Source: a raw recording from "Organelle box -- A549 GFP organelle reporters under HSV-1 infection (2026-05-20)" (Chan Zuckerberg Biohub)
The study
Live A549 human lung adenocarcinoma cells, each well carrying one GFP-tagged organelle marker, were left uninfected or infected with mCherry-tagged herpes simplex virus 1 (HSV-1) at MOI 3 and imaged on a spinning-disk confocal every 3 h.

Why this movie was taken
It is one field of the uninfected control (well A5) for the RPL36 marker, to be compared with infected fields from well B5. Nobody chose it for what it shows, so it may be uneventful. Top left: GFP-tagged RPL36, a marker for ribosomes, as a maximum projection that may not span the cells' whole depth. Top right: label-free phase, one plane. Bottom left: the virus's mCherry channel, one plane; no virus was added to this well. Bottom right: Hoechst (DNA), one plane. There are 8 frames, at 0 to 21 h after virus was added to the infected wells; cells can move, divide or detach unseen between frames. Scale 0.349 µm per pixel. Fluorescence is shown at fixed contrast with gamma 0.7, and the brightest parts can saturate. Bleaching, drift and focus were not corrected. Fields of one well may overlap and are not independent replicates.

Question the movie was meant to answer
Without virus, how do the ribosome marker, the nuclei and the cell layer look over 21 h, and what, if anything, changes?

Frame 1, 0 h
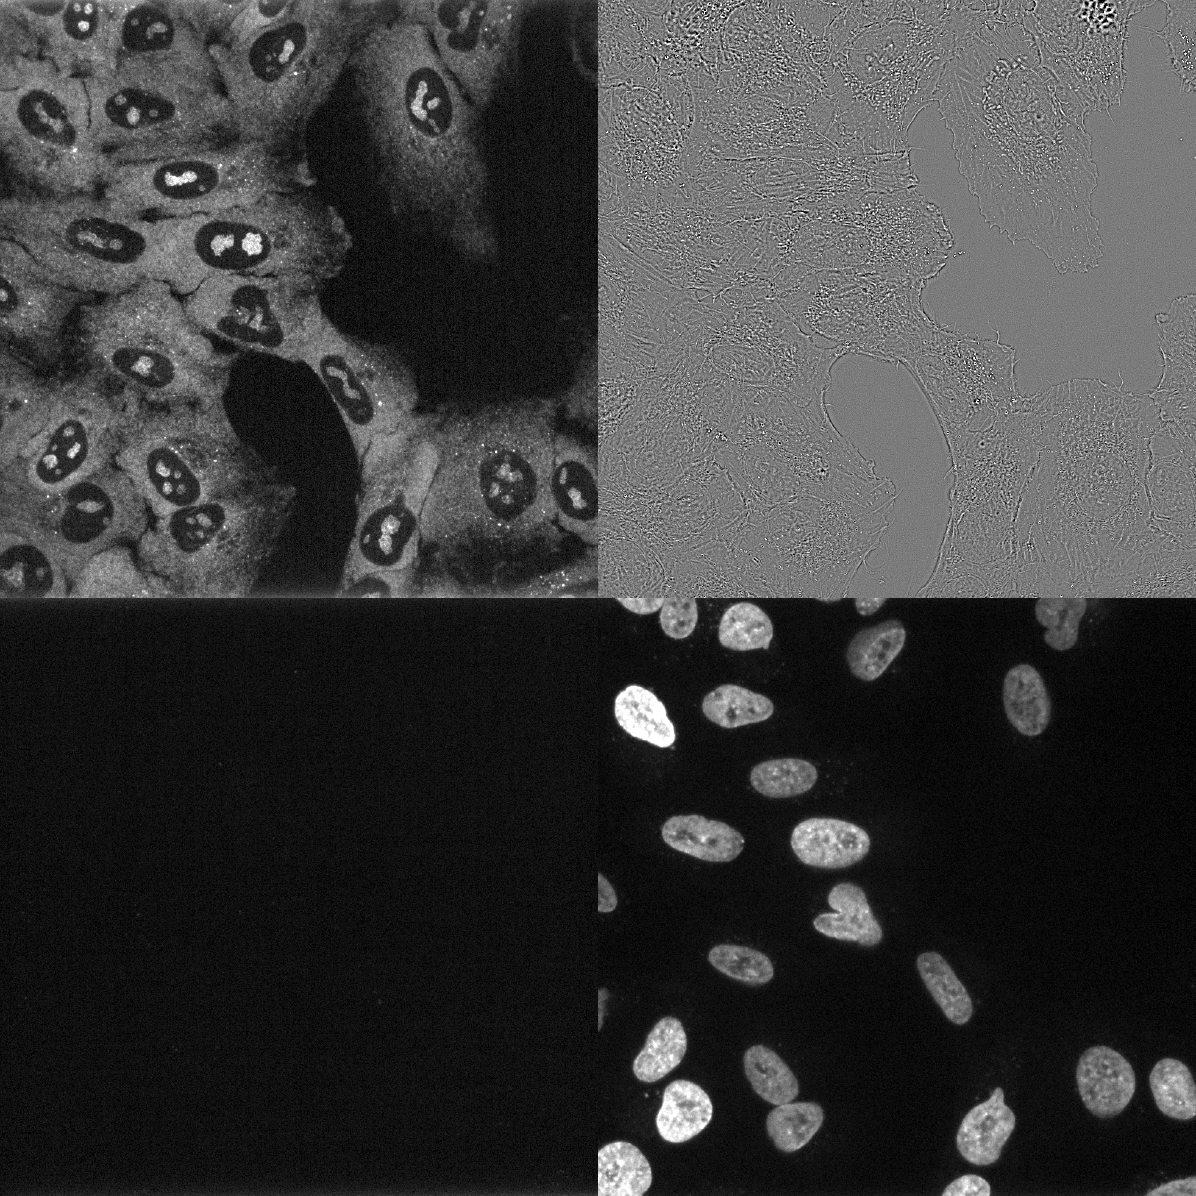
These A549 lung cancer cells are making and using ribosomes, and GFP-tagged RPL36, a large-subunit protein, marks both ends of that supply line. From other work, RPL36 is made in the cytoplasm, imported into the nucleus and built onto ribosomal RNA precursors in nucleoli; the pre-60S particles are then exported to mature and translate. HSV-1 depends on host ribosomes and remodels the nucleus, so this uninfected well shows how much nucleoli, nuclei and layer change on their own.

At 0 h the distribution fits active ribosome production. RPL36 fills the cytoplasm, is concentrated in one to several compact or lobed nucleoli per nucleus, and is sparse in the nucleoplasm, probably because subunits pass through quickly. A still image cannot measure that flux, and some tagged protein may be unassembled. The small bright cytoplasmic puncta are unidentified.

Hoechst shows mostly smooth, oval interphase nuclei, some with dark holes where nucleoli exclude DNA. One is deeply notched, a common irregularity in cancer lines, and no mitotic figures are evident. Differences in Hoechst brightness may reflect DNA content, dye uptake or focus. The cells are flat and spread but not confluent, with ruffled or fibrous free edges around open gaps they could move into. The mCherry channel is blank, as expected without virus.

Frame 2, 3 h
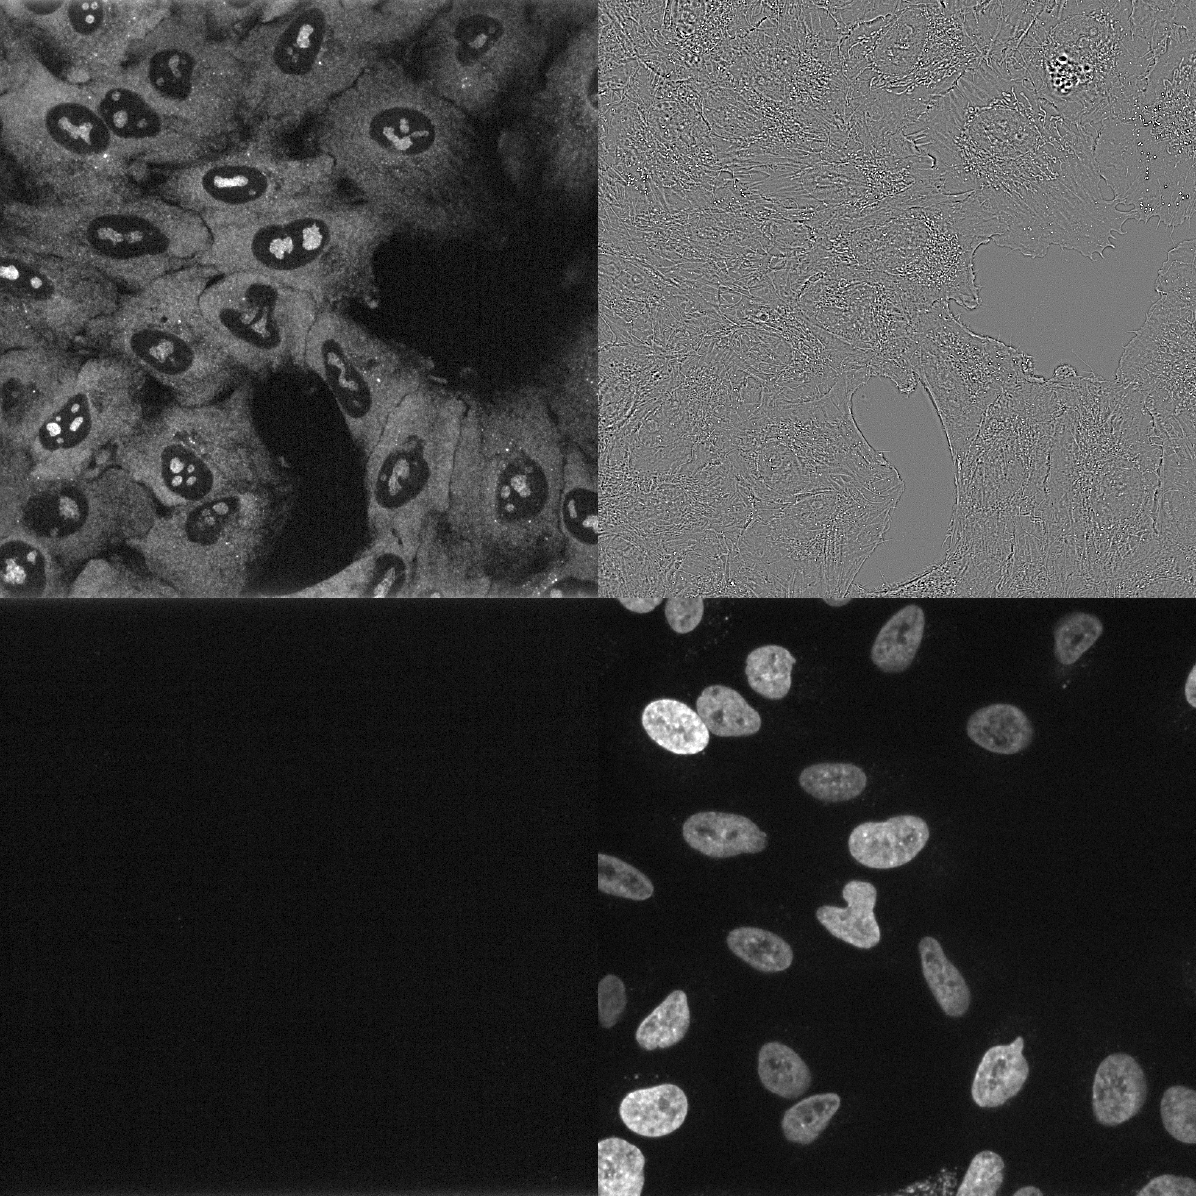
Over these 3 h the cells mainly spread and migrate into the open spaces. The partly isolated cell bordering the large gap has turned its nucleus and spread a broad sheet toward its neighbours, shrinking the gap. Nuclei behind the opposite margin have advanced toward it by unequal amounts while the notched nucleus stayed nearly in place, so this is cell movement, not stage drift. The driver is probably actin-based protrusion with adhesion turnover. RPL36 looks nearly absent from the new sheets that phase reveals, probably because they are too thin to hold much ribosome-rich cytoplasm.

Ribosome organisation persists: nucleoli stay bright against sparse nucleoplasm, and the advancing cell keeps its paired nucleolar lobes even as its nucleus bends into a bean shape. One nub-bearing nucleus has dimmer nucleoli, but focus or projection depth could explain that. The notch and nub survive, so irregular nuclei are part of this uninfected baseline. No mitosis or cell death is evident, and mCherry remains blank.

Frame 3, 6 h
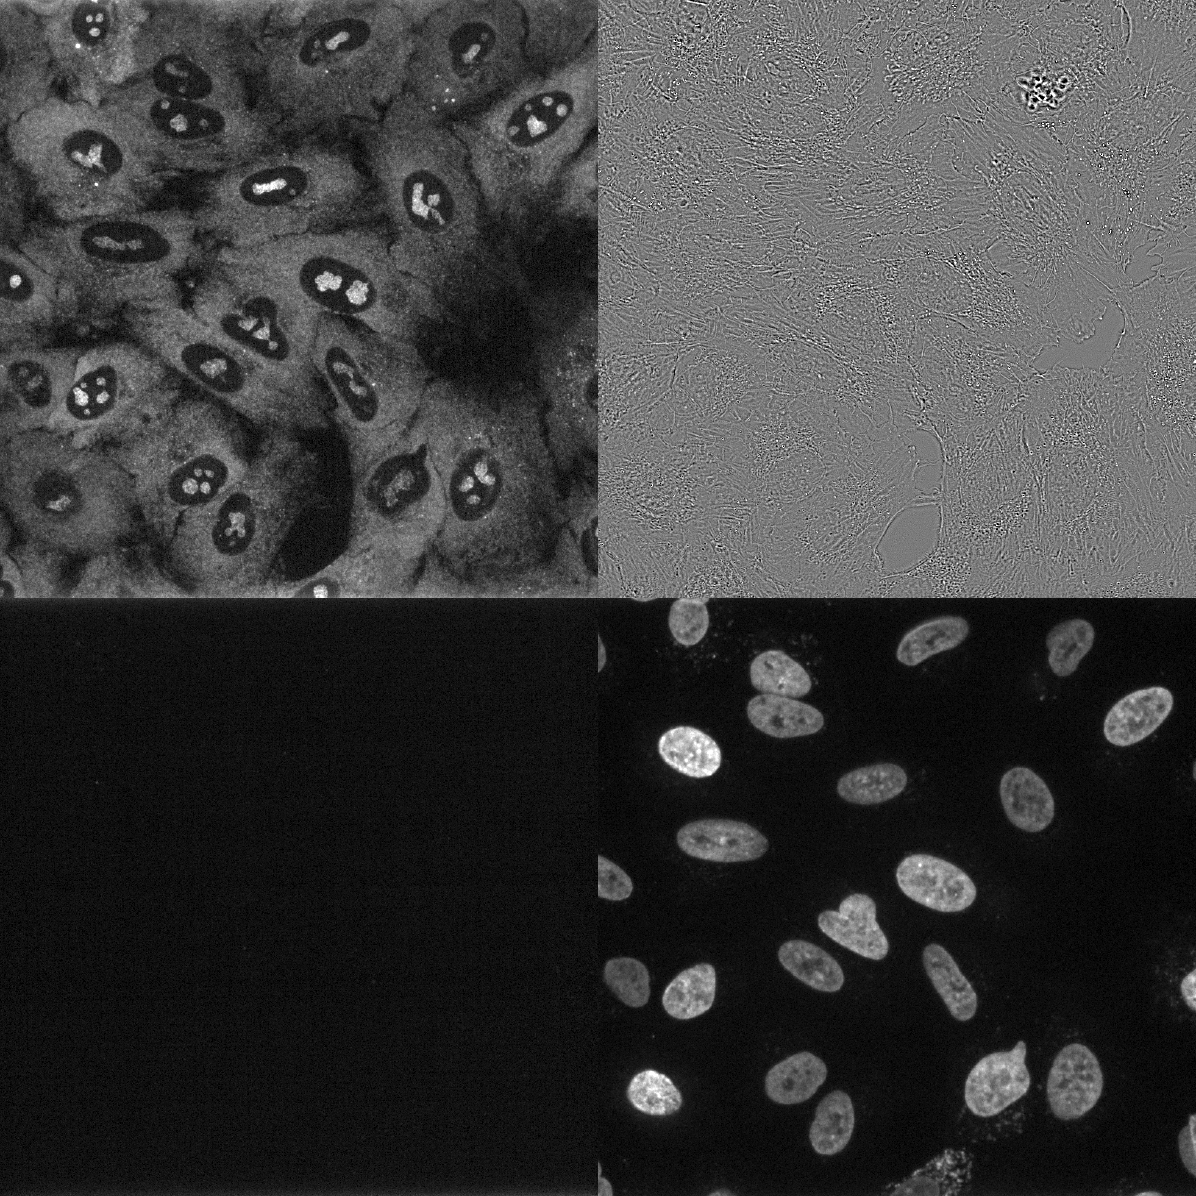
The cells have almost sealed both openings by spreading and migrating. Phase shows only a small remnant of the large gap, while sheets from opposite sides now bridge the lower one and split it into small pockets. RPL36 still leaves much of this newly covered ground dark, which strengthens the idea that thin lamellae advance ahead of ribosome-rich cytoplasm.

The nuclei reshape as their cells move, probably under changing cytoskeletal forces. The bean-shaped nucleus has rounded into a smooth oval with both nucleolar lobes intact, and the notch has become shallower. The nub persists, as do the dimmer nucleoli beside it, so a passing focus change is a less likely explanation for that dimness. Elsewhere RPL36 remains strongly nucleolar, consistent with continuing ribosome assembly.

One nucleus at the lower left has shrunk by about 30%, from roughly 390 to 270 µm², and its Hoechst has become more speckled without becoming brighter. Its RPL36 bodies are weak, but they already were at 0 and 3 h, so that is not a new loss. Early prophase, pre-death condensation or focus could explain the compaction. No clear mitosis or death is visible, and mCherry stays blank.

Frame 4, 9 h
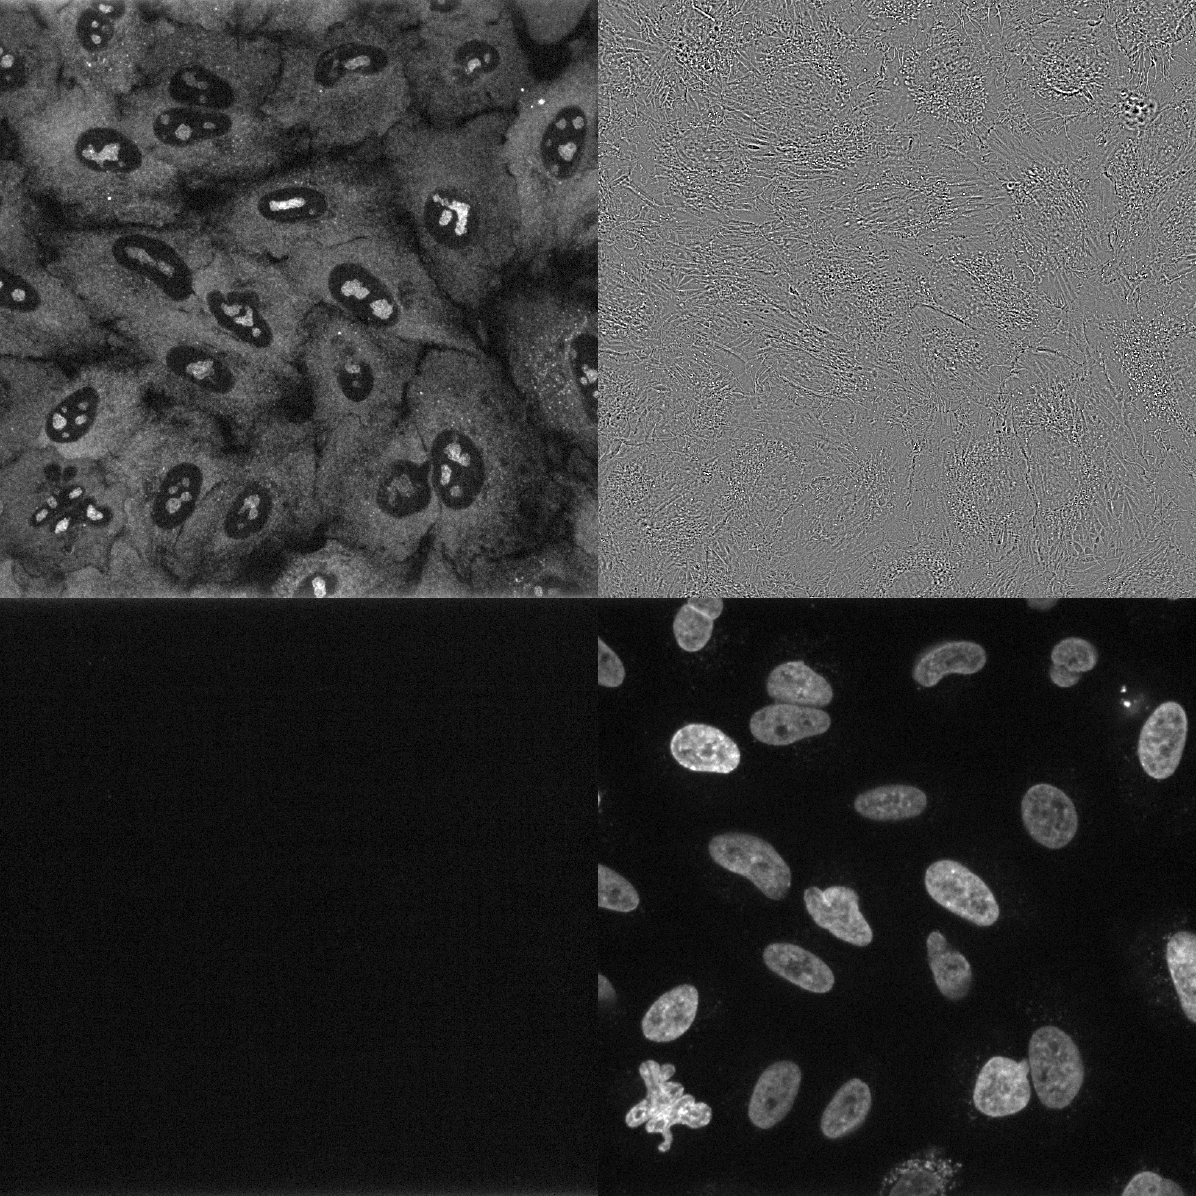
The cell at the lower left has probably passed through mitosis unseen. Its compact, speckled nucleus from 6 h is now a large flower of joined lobes, covering roughly 515 µm², with no second nucleus standing apart from it. This favours early prophase over pre-death condensation as the earlier reading. The envelope may have re-formed around one scattered chromosome mass, as in mitotic slippage, or two lobed sister nuclei may still touch or overlap in this single Hoechst plane; interphase lobing is also possible. Several bright RPL36 bodies lie within the lobes, suggesting that ribosome assembly has resumed in rebuilt nucleoli. The cell stays flat and spread, which argues against apoptosis.

The cell that first bordered the large gap has loaded its nucleolus: total RPL36 in its bodies is about 40% higher than at 6 h, at least, because the brightest parts saturate. Its cytoplasm is no brighter, so this is not simply more tagged protein throughout the cell. More ribosome assembly, slower export or a change in focus could cause it.

Elsewhere the cells have closed both gaps, and phase shows an essentially continuous sheet, with RPL36 still sparse in its thin regions. Crowding and cytoskeletal forces probably keep deforming nuclei: one elongated nucleus has shortened and pinched at one end, and the nub-bearing nucleus now abuts its neighbour. mCherry stays blank, so these abnormal nuclear shapes arose without detectable virus.

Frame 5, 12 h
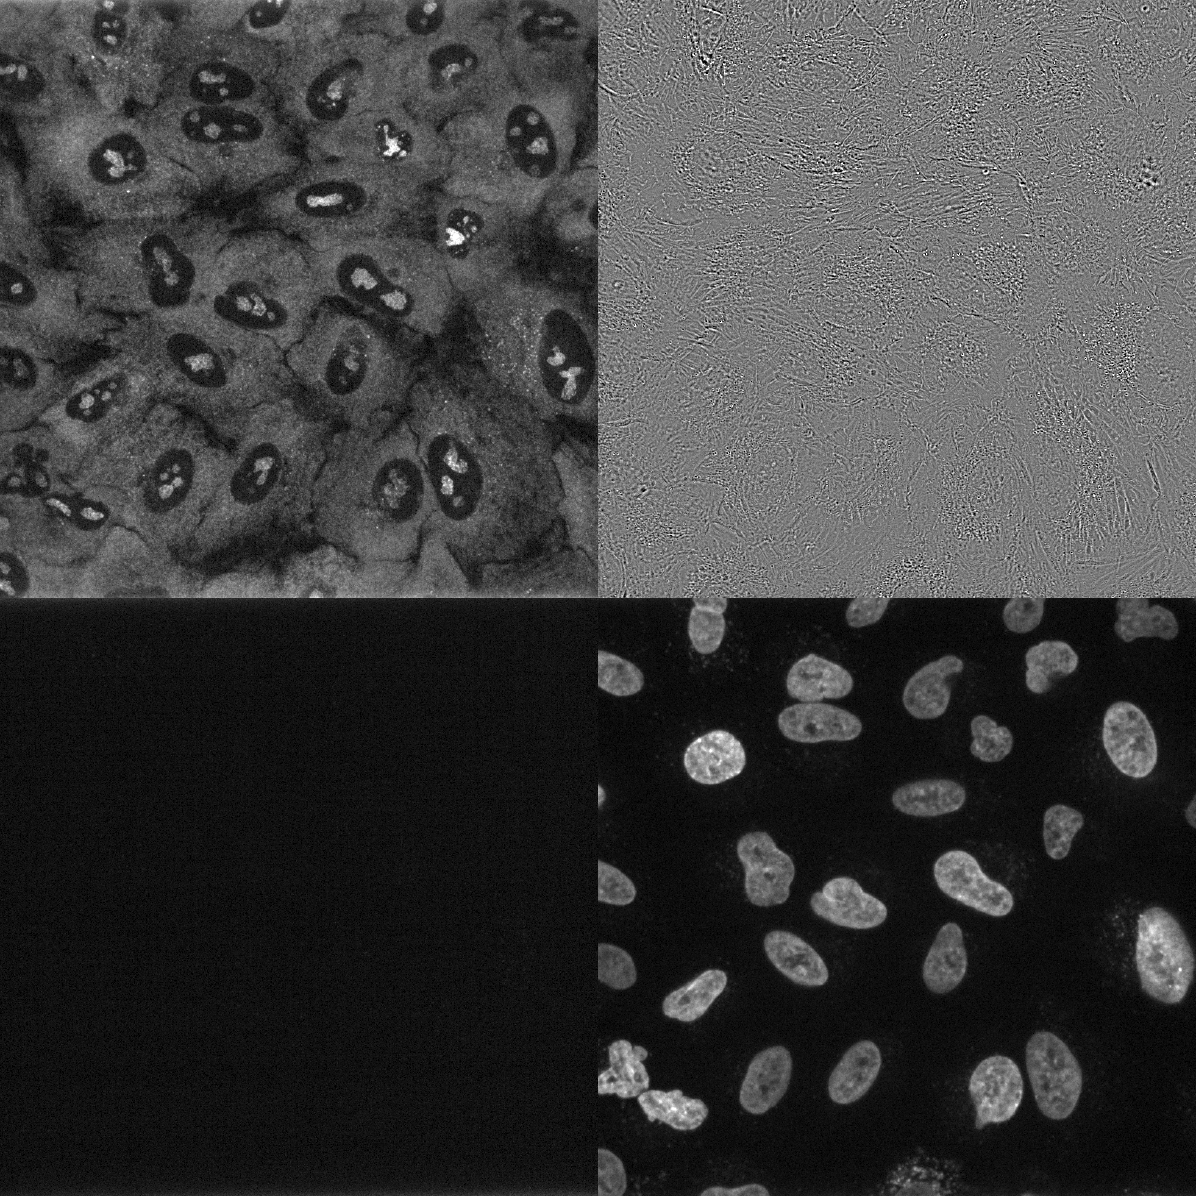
The cell that first bordered the large gap has very probably divided. Its large oval nucleus at 9 h is gone, and two nuclei, each slightly more than half its size (about 190 and 200 against 350 µm²), lie near its former position. Mitosis fell between frames, but both daughters already have decondensed Hoechst, one of them in a small three-lobed nucleus, and very bright RPL36 bodies, so nucleoli have re-formed and ribosome assembly has probably resumed. The mother's nucleolus was already this bright: the daughters' RPL36 bodies together hold about as much signal as hers did, allowing for saturation. Redistribution of her nucleolar pool could account for the brightness without a new surge, although RPL36 made since division may contribute.

The flower-shaped nucleus now appears as two irregular, touching bodies, each with RPL36-rich nucleoli. They share Hoechst almost equally and together match the flower's total, as two sister genomes would. This makes sisters that overlapped or stayed joined at 9 h more likely than one undivided nucleus. No clear boundary shows whether one cell or two hold them.

Other nuclei bend both ways: one elongated nucleus becomes peanut-shaped while the pinched nucleus smooths into a pear, consistent with reversible mechanical deformation in a crowded, migrating sheet. mCherry stays blank, so division and irregular nuclei belong to the uninfected baseline.

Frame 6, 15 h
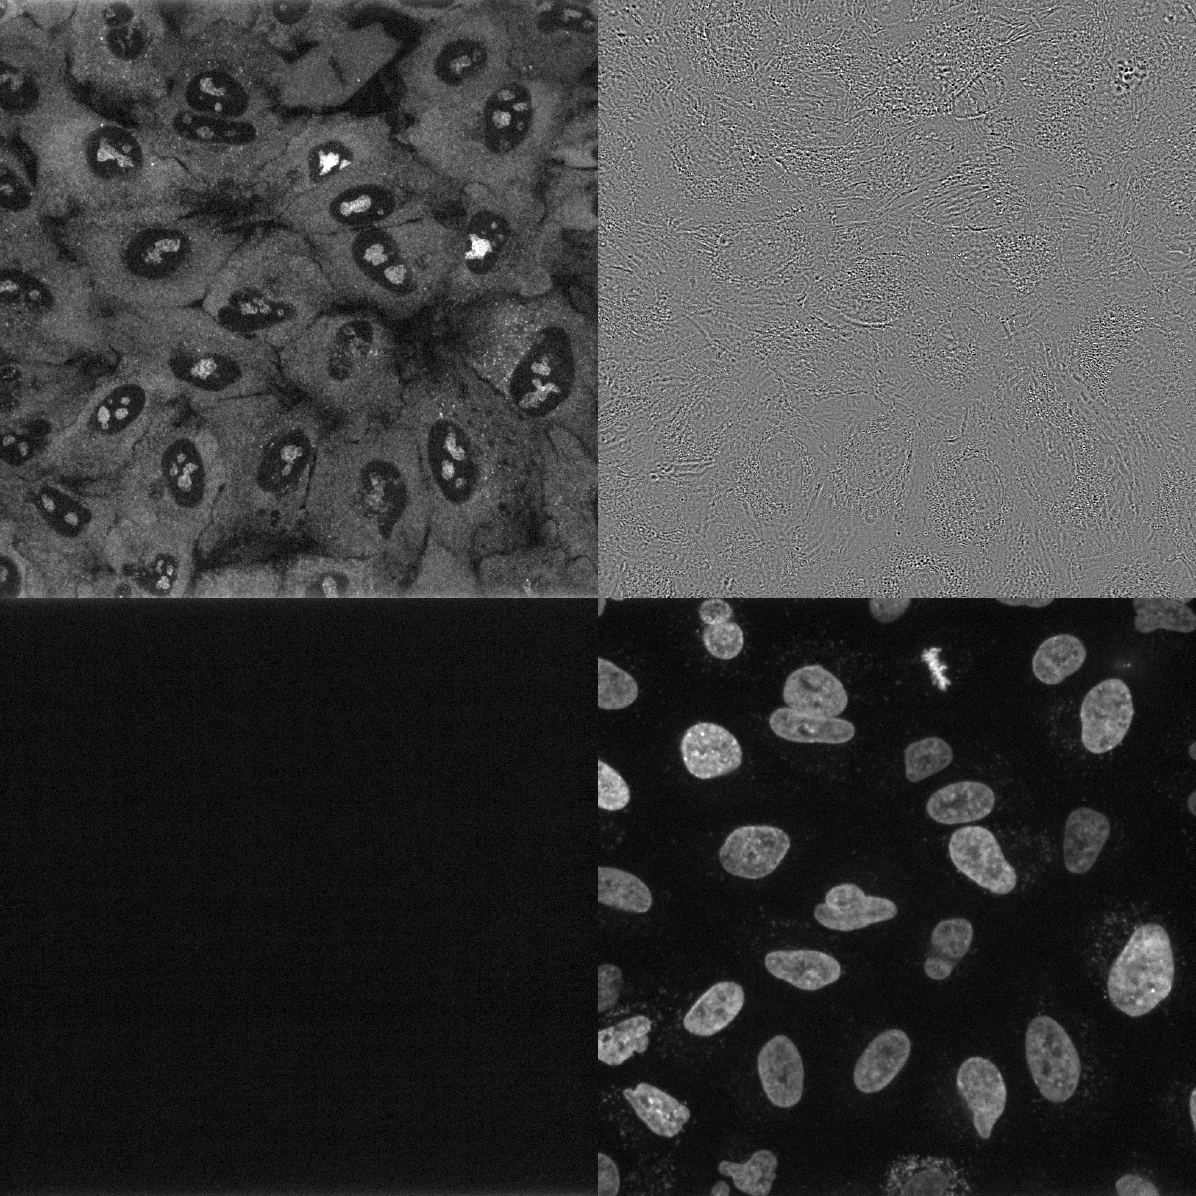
A cell near the top of the field is in metaphase, the first mitosis this movie captures directly. Its chromosomes form a compact, ragged-edged plate seen edge-on, where a comma-shaped interphase nucleus lay at 12 h. RPL36 has lost its nucleolar bodies and dark nuclear outline and spread evenly through the cell. From other work, CDK1 activity shuts down ribosomal RNA synthesis and nucleoli disassemble in mitosis. Dark borders in RPL36 suggest the cell has partly retracted from its neighbours, though it stays angular.

The 12 h daughters have moved apart, from about 40 to 62 µm between nuclei. The three-lobed nucleus has smoothed but hardly grown, while its sister has enlarged from about 200 to 270 µm². Both keep one dominant, very bright RPL36 body, and their combined nucleolar signal has risen by at least a third while other nucleoli have not brightened. This suggests nucleoli filling in early G1, perhaps with some fusion.

The two flower-derived nuclei are now clearly separated, making delayed sister separation more plausible, though a binucleate cell remains possible. The peanut-shaped nucleus has rounded, while the pear has constricted into a large and a small lobe, so deformation still runs both ways. The pear's RPL36 bodies have faded and broken up, which may reflect overlying cytoplasm or changing nucleoli. mCherry stays blank.

